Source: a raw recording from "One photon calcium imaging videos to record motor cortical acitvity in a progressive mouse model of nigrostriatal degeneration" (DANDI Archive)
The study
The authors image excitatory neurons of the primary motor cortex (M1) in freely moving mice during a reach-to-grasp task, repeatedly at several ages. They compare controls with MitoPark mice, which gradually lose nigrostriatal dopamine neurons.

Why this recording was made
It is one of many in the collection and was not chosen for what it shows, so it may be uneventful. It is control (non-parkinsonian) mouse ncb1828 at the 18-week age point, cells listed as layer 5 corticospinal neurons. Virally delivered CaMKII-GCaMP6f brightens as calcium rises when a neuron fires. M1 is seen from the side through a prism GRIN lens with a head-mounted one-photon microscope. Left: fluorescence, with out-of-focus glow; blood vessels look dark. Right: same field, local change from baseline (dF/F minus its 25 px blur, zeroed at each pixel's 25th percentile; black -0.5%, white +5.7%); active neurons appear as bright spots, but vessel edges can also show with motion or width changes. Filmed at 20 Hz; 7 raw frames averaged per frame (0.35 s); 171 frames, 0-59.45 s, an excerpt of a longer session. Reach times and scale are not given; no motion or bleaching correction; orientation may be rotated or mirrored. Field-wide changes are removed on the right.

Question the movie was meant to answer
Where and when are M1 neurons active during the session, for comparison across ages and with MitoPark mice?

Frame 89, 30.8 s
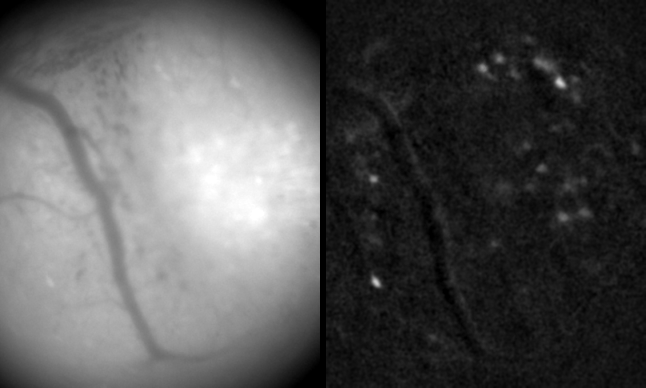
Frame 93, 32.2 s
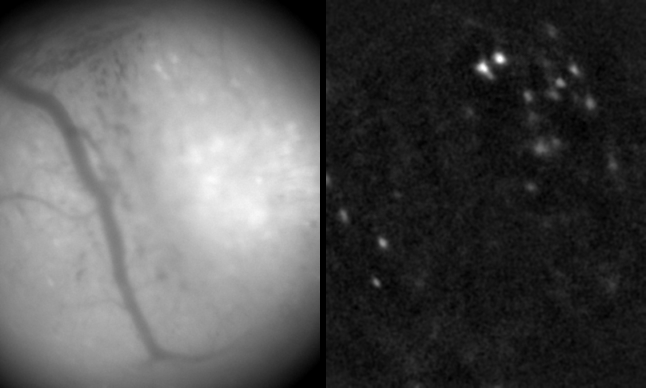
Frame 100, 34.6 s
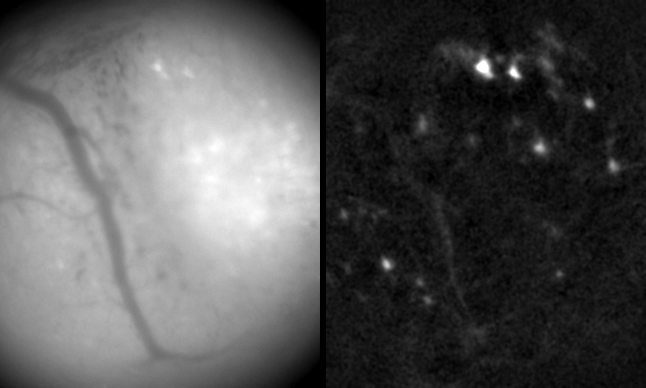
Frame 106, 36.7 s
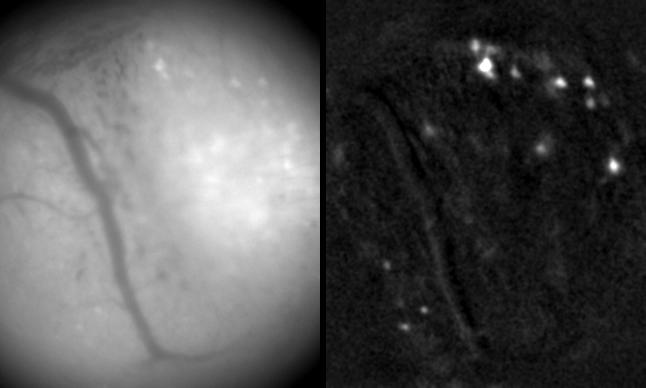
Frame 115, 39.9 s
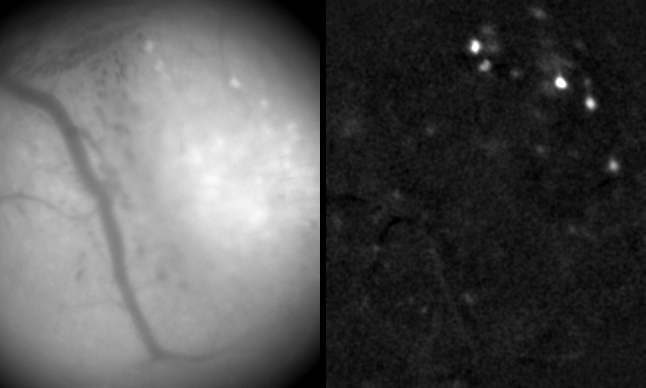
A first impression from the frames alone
An inner pair of neurons is recruited together at least three times without dependable participation of the third cell in the row. Seen: the two sites that switch on together near 45.2 s and 48.6-49.0 s (notes) also appear together, faintly, at the same positions at 30.8 s, when the third cell in the row is not evident. The 30.8 s event is not in the notes. The whole-minute correlations in the summary (0.70 for the pair, 0.34 for the third cell) agree. Established: cortical neurons that share input can form recurring subgroups. Inference: the pair may be a small co-recruited group and not just adjacent cells in the same wave. Signal spread between neighbours or two parts of one cell remain possible.

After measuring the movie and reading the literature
Neighbouring motor-cortex neurons switch on together, plus a third
In one minute from one control mouse, two neighbouring motor-cortex spots brightened in the same third of a second five times (two of the five weak), and a third, more distant spot clearly joined three times, which looks like an ordinary small group of co-active cells, not a private pair.

What could not be tested comes first: the full session, 20 Hz onset order, demixed raw traces and reach times are all unavailable. 'Together' therefore means within one 0.35 s frame, and no cause is shown.

Within those limits the observation holds. Two neighbouring spots, A and B, rise in the same frame at 4.9, 30.8, 41.3, 45.2 and 48.6 s: five times at a lenient threshold, four at a middle one, three at a strict one, and no time shift of 159 matches any of these counts. The 30.8 s event is strong in both while the third cell in the row, C, is silent. C follows one frame later in two of five events. At threshold 3, five of A's seven and five of B's seven rises are joint, so the link is frequent but not obligatory.

The signal looks neural. Motion is below half a pixel, control spots do not follow, and C's far brighter transient does not lift B. A fires without B at frame 64 and B without A at 136, which argues against one cell or simple light spread; neither is fully excluded. Two measurements go against an easy reading. The left panel gives a weaker pair correlation (0.33) and loses joint events, but B is clipped at display white at frames 89 and 140. Also, frame 89 is the largest field-wide brightening of the clip. That brightening cannot be the whole account: frames 15 and 140 have none of note, other large brightenings lack the pair, and regression leaves 0.59.

The interpretation narrows. The strongest rises at frames 89 and 140 involve exactly three of 112 sites: A, B and a more distant spot G, 54 pixels from A. G is clear in three of five joint events and weak in two. It also rises with A when B does not. Its membership is field-wide significant only at the lenient threshold; at the stricter one, some site does as well in 6 to 46 of 156 shifted sets. A small co-active group fits better than an adjacent pair, but five events cannot settle it. Over all 6,210 pairs a correlation this high arises by chance in one shuffle in ten; within the row of three p is 0.007.

The pair was not established at 20 weeks. Tight neighbour pairs above chance occur in two of five other movies, too few for a genotype claim.

The source preprint plots pair correlations across all cells and finds no group difference. The nearest opened paper reports coactive deep-layer motor cells in macaque, unrelated to distance, and mouse layer 5B neighbours show no special correlation. This is an ordinary new example of a known kind; corticospinal identity is unknown here.

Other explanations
1) Optical spread/shared neuropil: about 0.1. Against: C at 23-26 noise units leaves B near 0 at frames 125-129, five empty control spots correlate -0.22 to 0.09, and A at 64 gives B 0.8. For: small spread at 23 px is not excluded (B 13+/-3 grey levels at frame 83). No demixing was run.
2) Two parts of one cell: about 0.1. Against: changing ratio, A without B at 64, B without A at 136. Local dendritic signals could mimic this.
3) Chance plus selection by eye: about 0.1. For: field-wide corrected p about 0.1, events few. Against: 0 of 159 shifts; same sites return at 89 and 140.
4) Whole-field brightness change: about 0.05. For: frame 89 is the largest field-wide rise of the clip and 130 the sixth; A and G correlate with field rises (0.33, 0.36; all-site 95th percentile 0.21). Against: 140 ranks 40th and 15 ranks 115th; other large rises give no joint event; AB stays 0.59 after regression; 3 of 112 sites respond. A shared movement could drive both.
5) Motion or vessel edge: rejected.
6) One passing wave over adjacent cells: not supported; other sites do not rise and AB lag is zero at 0.35 s.

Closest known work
Nearest: PMC12192352 (opened in part): GCaMP6f microendoscopy in deep-layer M1/SMA of macaques reports coactive pairs and recurring sequences unrelated to distance. Same kind of result; differs in species, demixing and statistics. Left as new here: only this example, in a mouse, in one minute. PMC13252005 (opened in part, source): same dataset, correlation distributions. PMC9620742 (opened in part): mouse layer 5B PT and IT neurons show weak pair correlations with no dependence on distance; clusters under about 50 um not excluded. PMC10312288 and PMC8376248 (not opened): motor-cortex coactivity networks; stable visual-cortex ensembles. PMC6757377 (not opened): corticospinal ensembles by projection.

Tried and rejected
Motion, large-range bleed-through, field-wide flash as sole cause, pair as strongest in the field (34 pairs higher in r, 2 in difference r), exclusivity to two adjacent cells. My earlier G null (22 of 500) used a four-frame window and allowed shifts back onto the real events; it is replaced by a check. My earlier statement that G joins all five events is narrowed to 3 clear and 2 weak, and my claim that the left panel agrees is narrowed because B is clipped there. Same pair at 20 weeks: inconclusive. Not possible here: 20 Hz onset lags, full session, CNMF-E demixing of raw data, reach alignment, red channel. The 7-frame averaging can make lags under 0.35 s look simultaneous; the right panel's 25 px blur subtraction tends to depress, not create, neighbours' signals; the one-minute excerpt limits event number.

